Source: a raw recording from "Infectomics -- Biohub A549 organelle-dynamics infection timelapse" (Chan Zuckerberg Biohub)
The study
Live A549 human lung adenocarcinoma cells carrying fluorescent reporters are filmed by correlative label-free and light-sheet microscopy, with or without virus. With this marker the archive holds 45 dengue fields (five wells) and 9 uninfected control fields (one well).

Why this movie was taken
It is one of many fields in a systematic collection on organelle dynamics during infection, not chosen for what it shows, and may be uneventful. Cells in well A2 received dengue virus at MOI 5. Left panel: fluorescence, green = G3BP1 (cytosolic; gathers in stress granules), magenta = pAL40, a viral infection reporter. The record does not explain pAL40; from general knowledge, flavivirus sensors of this kind are anchored in the endoplasmic reticulum and move into the nucleus once cut by the viral protease. Right panel: label-free phase of the same field, one plane. 67 frames, 30 min apart, 5 to 38 h after infection (taking the archive's 'hours post perturbation' as the first frame); 0.227 µm per pixel. Fluorescence is a projection that may not span the cells' whole depth, at gamma 0.7 and fixed contrast; the brightest parts can saturate. Bleaching, drift and focus are uncorrected.

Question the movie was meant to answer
Do the distributions of G3BP1 and the infection reporter, and the cells' appearance, change over this period, and if so when and in which cells?

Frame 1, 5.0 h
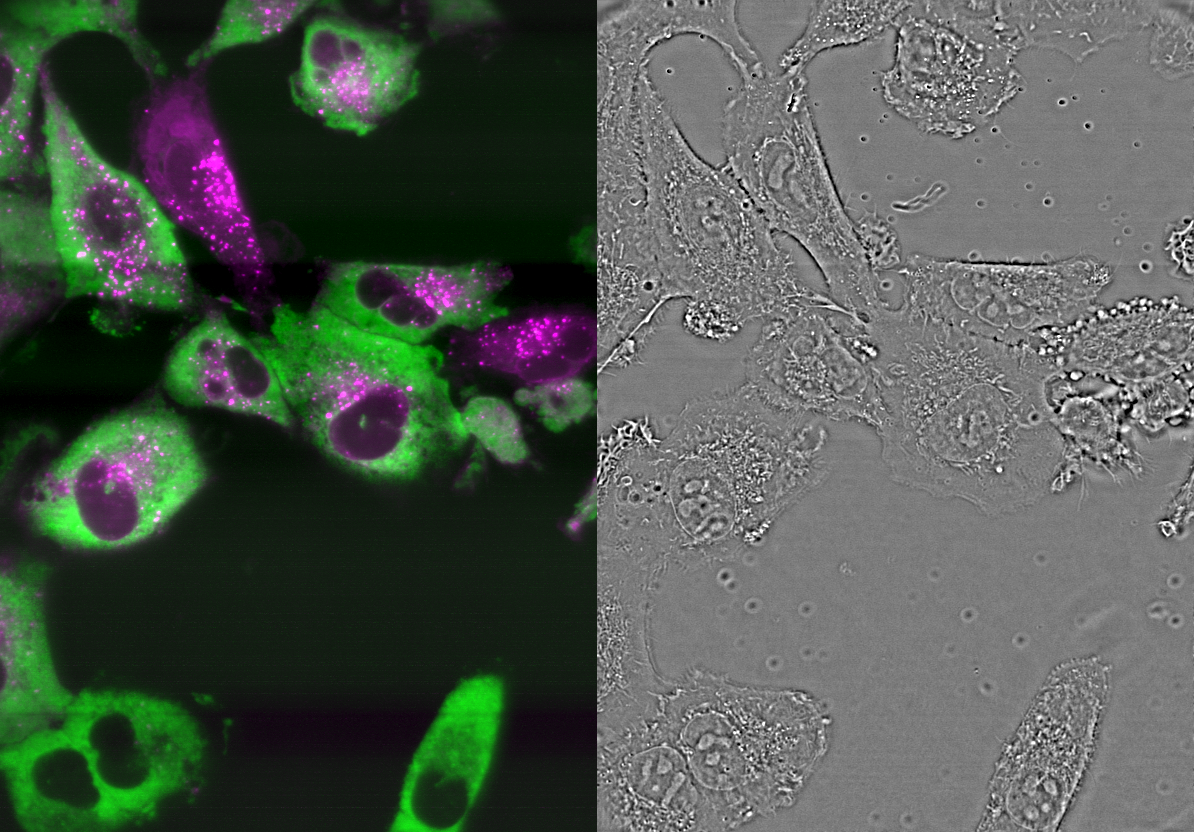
These A549 lung carcinoma cells carry two readouts of how dengue takes over a host. G3BP1 is an RNA-binding protein that normally stays dissolved in the cytosol. When translation initiation stalls, for example after PKR senses double-stranded RNA, it condenses with untranslated mRNA into stress granules, a response that in other work dengue often suppresses. Dengue enters by endocytosis and is translated and replicated on ER membranes, where its NS2B-NS3 protease cuts the polyprotein. If pAL40 works like similar sensors, that protease should also release it to the nucleus. The movie tests whether and when each cell shows either change.

At 5 h, the cells show no clear sign of either response. G3BP1 is smooth through the cytoplasm and excluded from nuclei, without stress granules. pAL40 sits mostly in perinuclear puncta, perhaps reporter clustered or held in lysosomes, which G3BP1 does not join. Several nuclei already carry a faint pAL40 signal, which could be baseline leakage or out-of-focus light rather than cleavage. Expression is uneven: two cells have pAL40 with little G3BP1, and the lower cells have G3BP1 with almost no pAL40, so they can report little about infection. Most cells are spread, with intact nuclei and nucleoli in phase; a few at the edge of the central cluster are rounded and blebbed.

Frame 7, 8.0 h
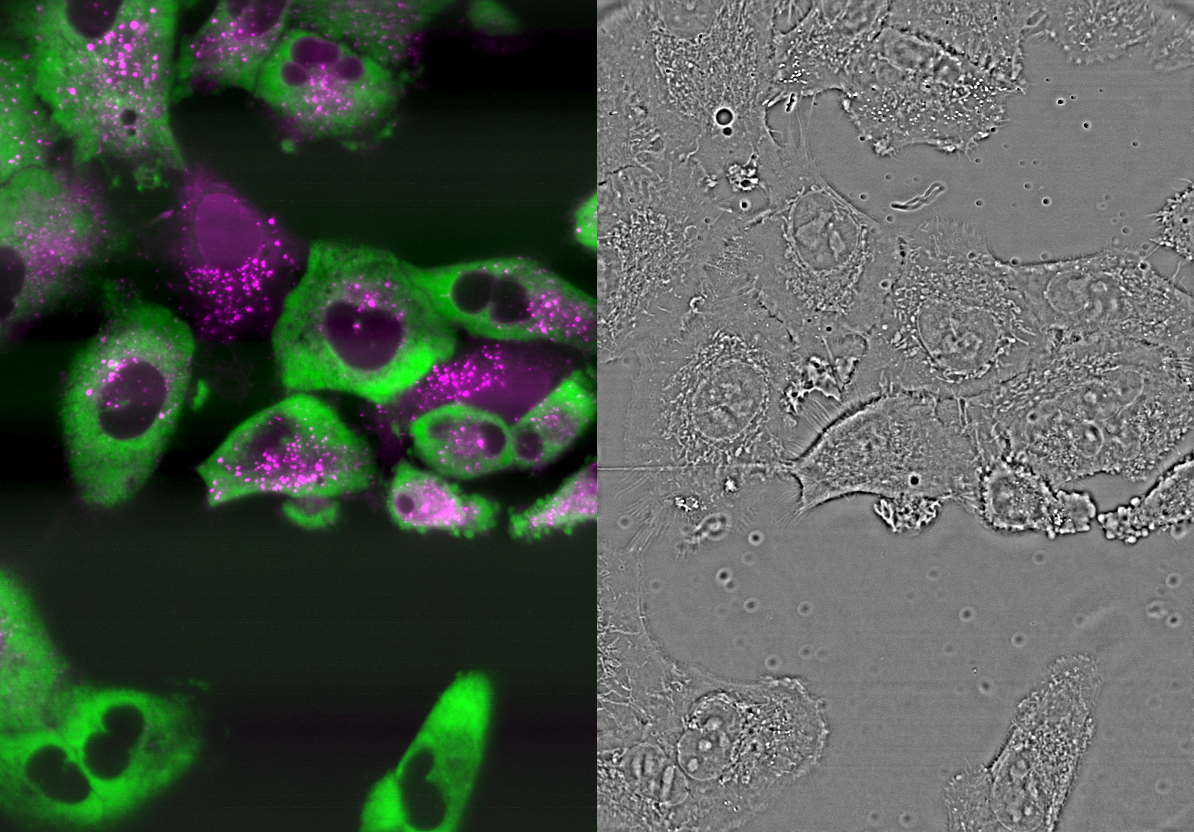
The cells are mainly migrating, with no stress granule response. G3BP1 stays smooth in every cell that expresses it, so at 8 h neither dengue RNA nor imaging stress has visibly condensed it. That fits an early stage, with too little exposed viral RNA to trigger PKR, but also uninfected cells.

The elongated upper-left cell pulls in its tail and crawls down into the gap beside the central cluster. Its pAL40 puncta travel with it, as vesicles or ER-bound clusters would. The rounded, blebbed cells at the cluster's edge respread within about an hour, so they were not dying; they may be daughters of a recent division. A small cell with a lobed or multiple nucleus has now contracted and blebbed in turn, with unknown outcome.

The pAL40-rich, G3BP1-poor cell flattens, and its nucleus now outshines the nearby cytoplasm. This could be the first released reporter, but thinning cytoplasm would give the same contrast, and one frame cannot decide.

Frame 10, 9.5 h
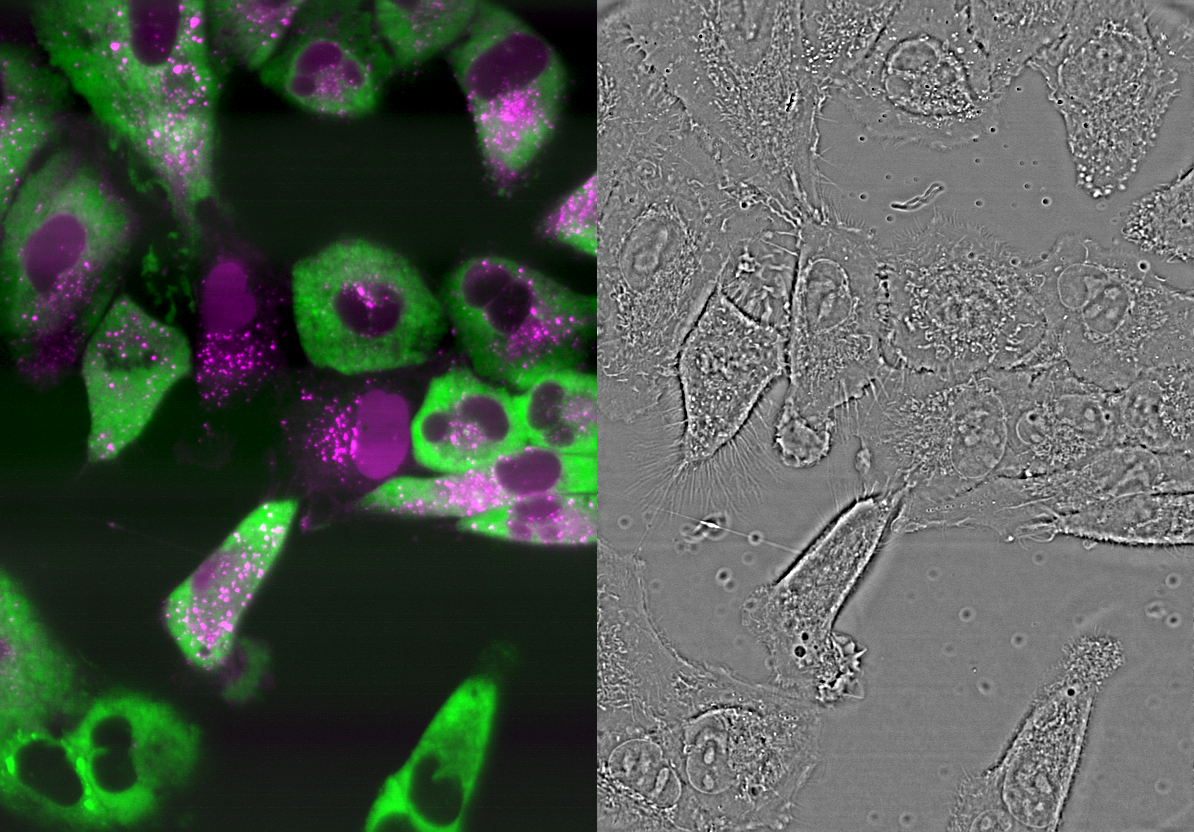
Two G3BP1-poor cells in and beside the central cluster are probably accumulating pAL40 in their nuclei. In both, the nuclear signal rises steadily over successive frames while the diffuse cytoplasmic signal fades, which supports redistribution over the flattening effect I raised at 8 h. If pAL40 is protease-released, this would be early NS2B-NS3 activity. Slow leakage is less likely, since reporter-rich cells in the uninfected fields keep dark nuclei, but the puncta persist and most G3BP1-rich neighbours here stay dim.

The first G3BP1 condensation appears in a cell that can report little about infection. At 9 h compact bright foci suddenly ring one nucleus of the two adjoining pAL40-poor lower-left cells, where G3BP1 was smooth at 8.5 h. Their sharp edges and abrupt onset suit condensates, perhaps stress granules, better than folded cytoplasm. No other cell joins.

The blebbed cells at the cluster's edge smooth out and stretch by 9.5 h, so the contraction seen earlier was reversible. Their neighbour breaks away and crawls into open space behind a ruffling front. The cell left of the cluster has abruptly retracted, leaving retraction fibres, perhaps before mitosis or from weakened adhesion.

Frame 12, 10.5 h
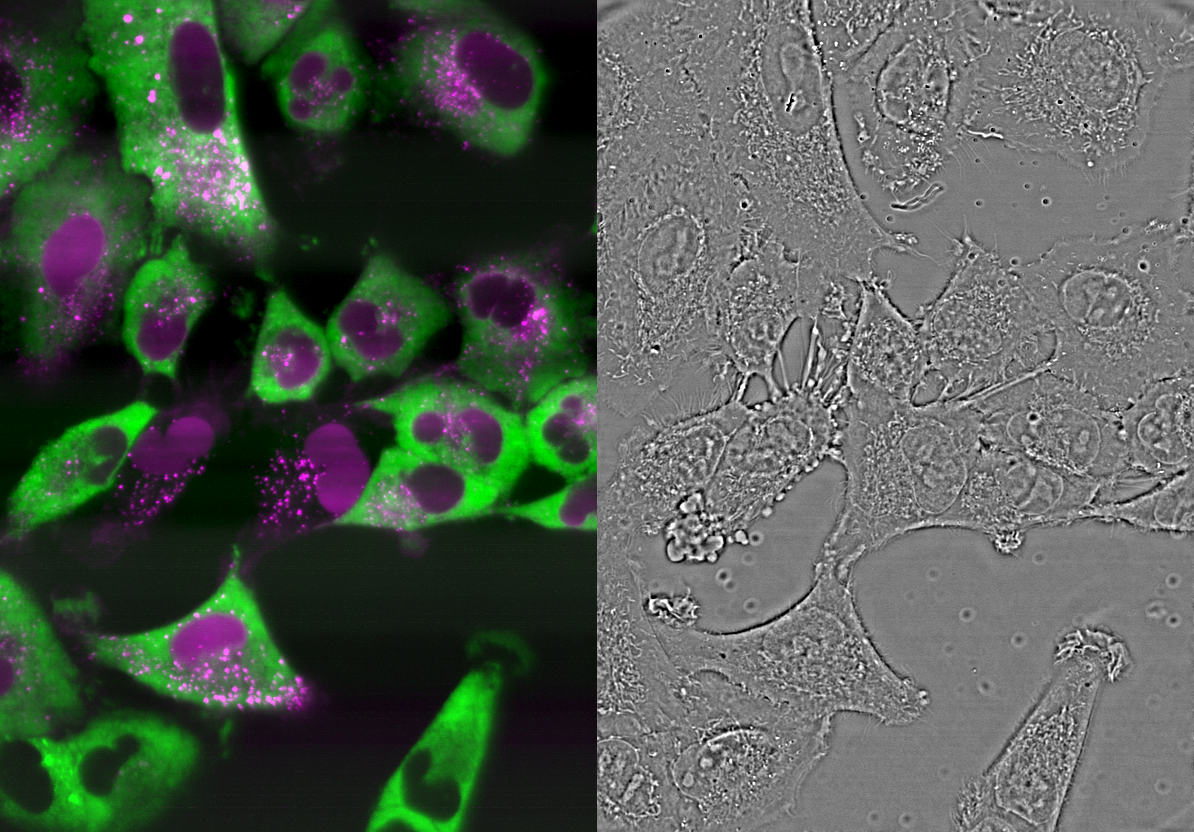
Two cells divide within this hour, so progress through mitosis is not blocked in them, infected or not. The cell that retracted at 9.5 h was indeed entering mitosis: two daughters flank its site at 10 h and have spread by 10.5 h. Its neighbour in the central cluster rounds at 10 h, with G3BP1 entering the former nuclear area as the envelope opens, then forms two daughters whose nuclei again exclude G3BP1. Envelope opening may also let pAL40 mix into new nuclei, so their faint signal is weak evidence of cleavage.

The two G3BP1-poor cells keep bright pAL40 nuclei but show no further clear rise. One contracts, blebs and largely respreads. The crawling cell spreads and its nucleus now stands out, as does that of the large cell at the left; these are candidates for release, although flattening could contribute.

G3BP1 remains smooth elsewhere. The foci around the lower-left nucleus are bright at 10 h and fewer and softer by 10.5 h, as condensates would look while dissolving, so they are better read as a brief, single-cell granule response than as thick cytoplasm.

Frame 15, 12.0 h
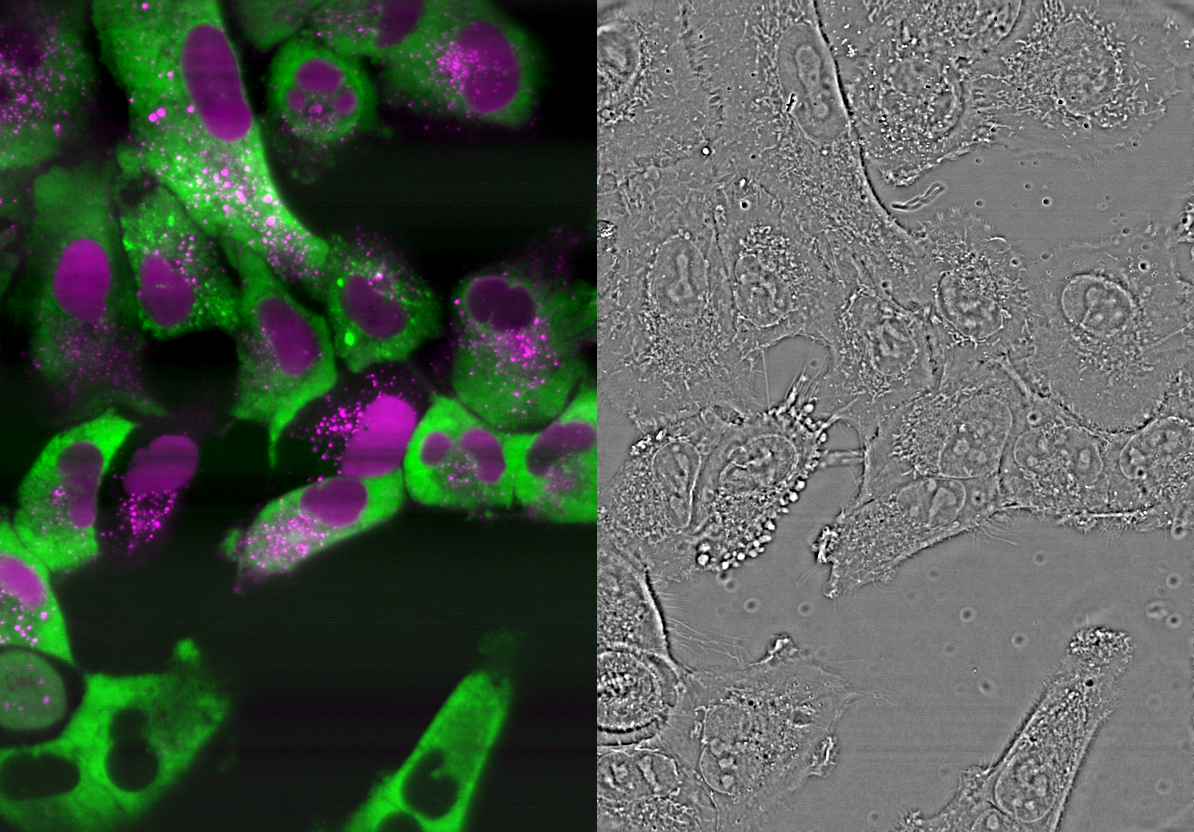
Stress granules are probably assembling in two cells above the central cluster, apparently one daughter from each of the divisions at 10 h. Small foci appear in the right one at 11 h, and both cells have them by 11.5 h. By 12 h some are larger and brighter while the surrounding G3BP1 is dimmer, as expected if it condenses with stalled mRNA, although flattening could also dim it. Most foci are separate from pAL40 puncta. Both sisters stay smooth, so leaving mitosis is not sufficient; viral RNA activating PKR is a plausible trigger, perhaps helped by post-mitotic stress. The smooth G3BP1 in most neighbours argues against a shock to the whole field, and the earlier lower-left foci have dissolved by 11 h.

The granule-bearing cells' nuclei hold only modest pAL40, whereas the G3BP1-poor cell in the cluster now has a distinctly brighter nucleus. That strengthens the case for reporter release there, though its compaction may add signal and its puncta persist. The two readouts therefore do not yet coincide.

The pAL40-rich crawling cell reaches the lower-left cells, where one has rounded with G3BP1 throughout, probably entering mitosis.

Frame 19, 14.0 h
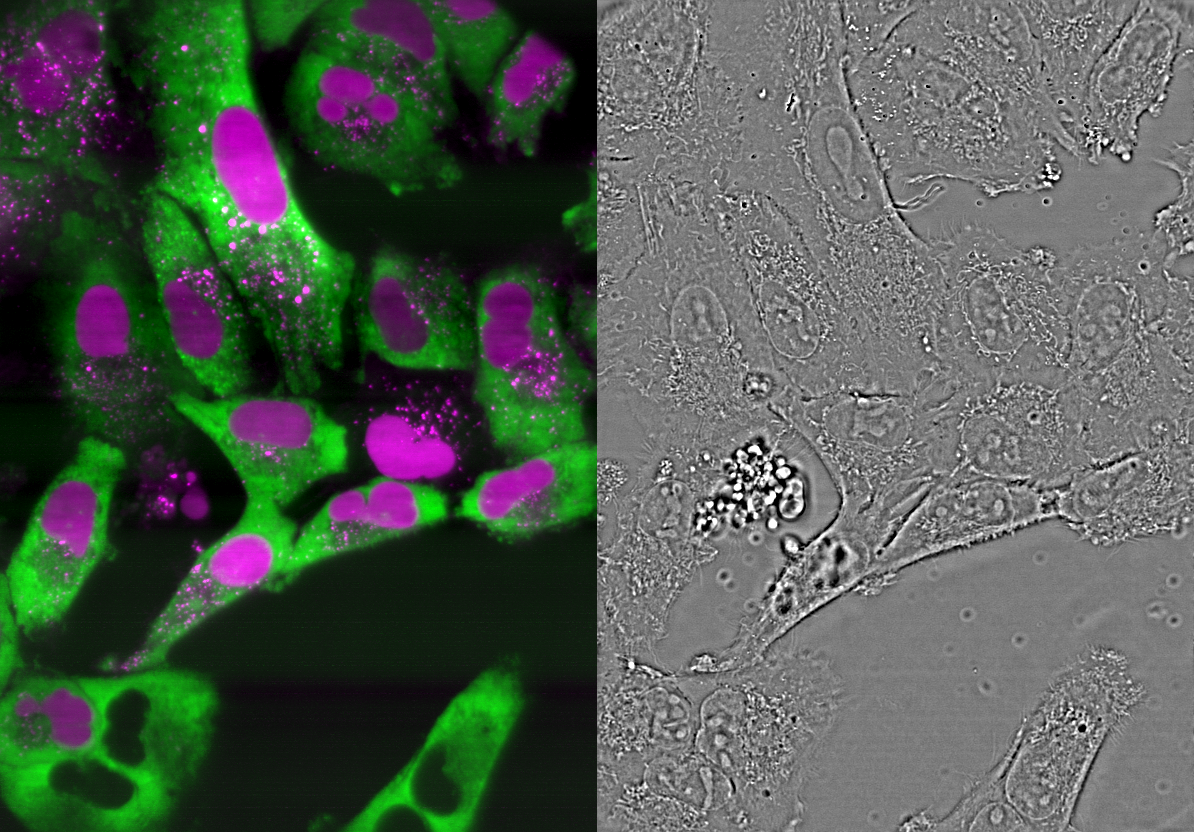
Reporter release now spreads to G3BP1-rich cells. Between 12.5 and 14 h, nuclear pAL40 rises stepwise in the elongated upper cell and the spindle-shaped cell below the cluster, while their diffuse cytoplasmic signal fades. Neither divides, so mitotic mixing cannot explain it. Nuclei in the uninfected fields show no such rise, which makes general leakage unlikely and viral protease activity the likely cause. The timing fits a published ER-anchored dengue reporter, which began entering nuclei at about 8 h and reached half its maximum at about 14 h in another cell line [PMC9640912].

The stress granules prove transient. In both cells they coarsen into fewer, larger foci by 13 to 13.5 h, as fusing condensates would, and by 14 h G3BP1 is nearly smooth again. Translation may have resumed, or the virus may have dispersed them. The right cell's nucleus stays dim, so granules and release remain uncoupled.

The rounded lower-left cell leaves mitosis by 12.5 h with a pAL40-filled, irregular nucleus. The G3BP1-poor cell beside the cluster dies between 13 and 13.5 h: it breaks into blebs, loses its nuclear signal and leaves small rounded bodies, resembling apoptosis. Its early bright nucleus makes infection a plausible cause, but reporter toxicity is possible.

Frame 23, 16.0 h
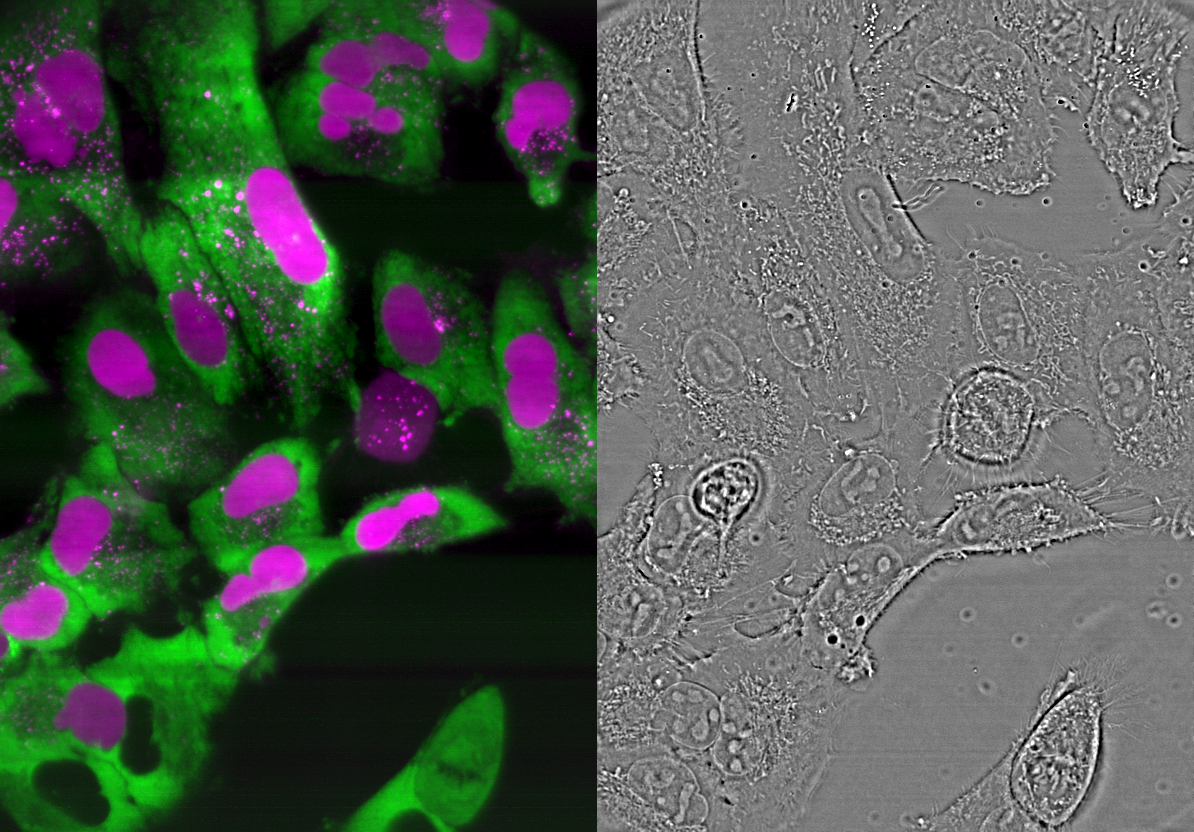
Reporter release keeps building gradually while cells continue to enter mitosis. In several G3BP1-rich cells of the central cluster, nuclear pAL40 strengthens through 16 h, consistent with accumulating viral protease activity. The two cells that formed granules brighten much less. At the lower left, two neighbouring cells still have reporter-free nuclei; the pAL40-bearing nucleus pressed against them belongs to the cell that left mitosis at 12.5 h, which has its own border and puncta. G3BP1 stays smooth, with no second round of stress granules.

The G3BP1-poor cell in the cluster rounds between 15.5 and 16 h, and its strong nuclear pAL40 spreads through the whole cell while the puncta persist. Envelope opening at mitosis is the best explanation, since it rounds without blebbing. The even spread suggests the nuclear pool is soluble, as released reporter should be, and distinct from the puncta. The lower-right cell also rounds, with G3BP1 filling the nuclear area except a dark central band, probably the metaphase plate.

The dead cell's remains compact into a rounded body as neighbours spread into its space; they may be engulfing it.

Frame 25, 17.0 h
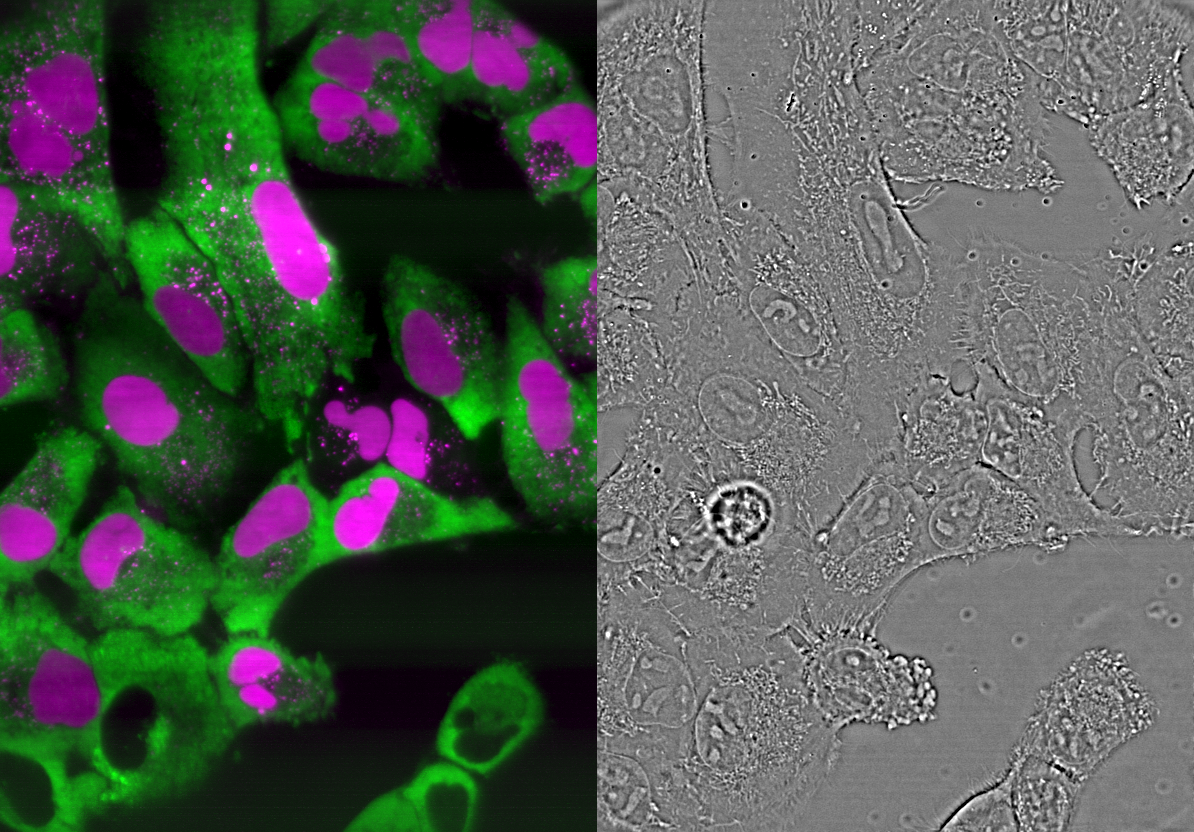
Both mitoses finish within half an hour, confirming that the G3BP1-poor cell had rounded to divide. Its pAL40, spread evenly through the mitotic cell at 16 h, is already concentrated in two daughter nuclei at 16.5 h, and by 17 h little diffuse cytoplasmic signal remains. Such fast recovery implies active import of a soluble pool, probably reporter freed before division, while the puncta stay outside, as expected for anchored or vesicular material. One daughter nucleus is lobed, perhaps from uneven reassembly. The lower-right daughters exclude G3BP1 from their nuclei but show almost no pAL40, so their infection state stays unreadable.

A cell beneath the cluster with a bright, two-lobed nucleus, distinct from the spindle-shaped cell that brightened by 14 h, loses its hold, contracts and blebs at its free edge. Its nucleus stays bright and G3BP1 smooth, so this may be migration or early injury.

G3BP1 patches appear on both sides of the dark nucleus in one pAL40-poor lower-left cell, where it was smooth at 16.5 h. A new granule cluster is plausible, though uneven thickness could contribute. Elsewhere, nuclear pAL40 is largely steady.

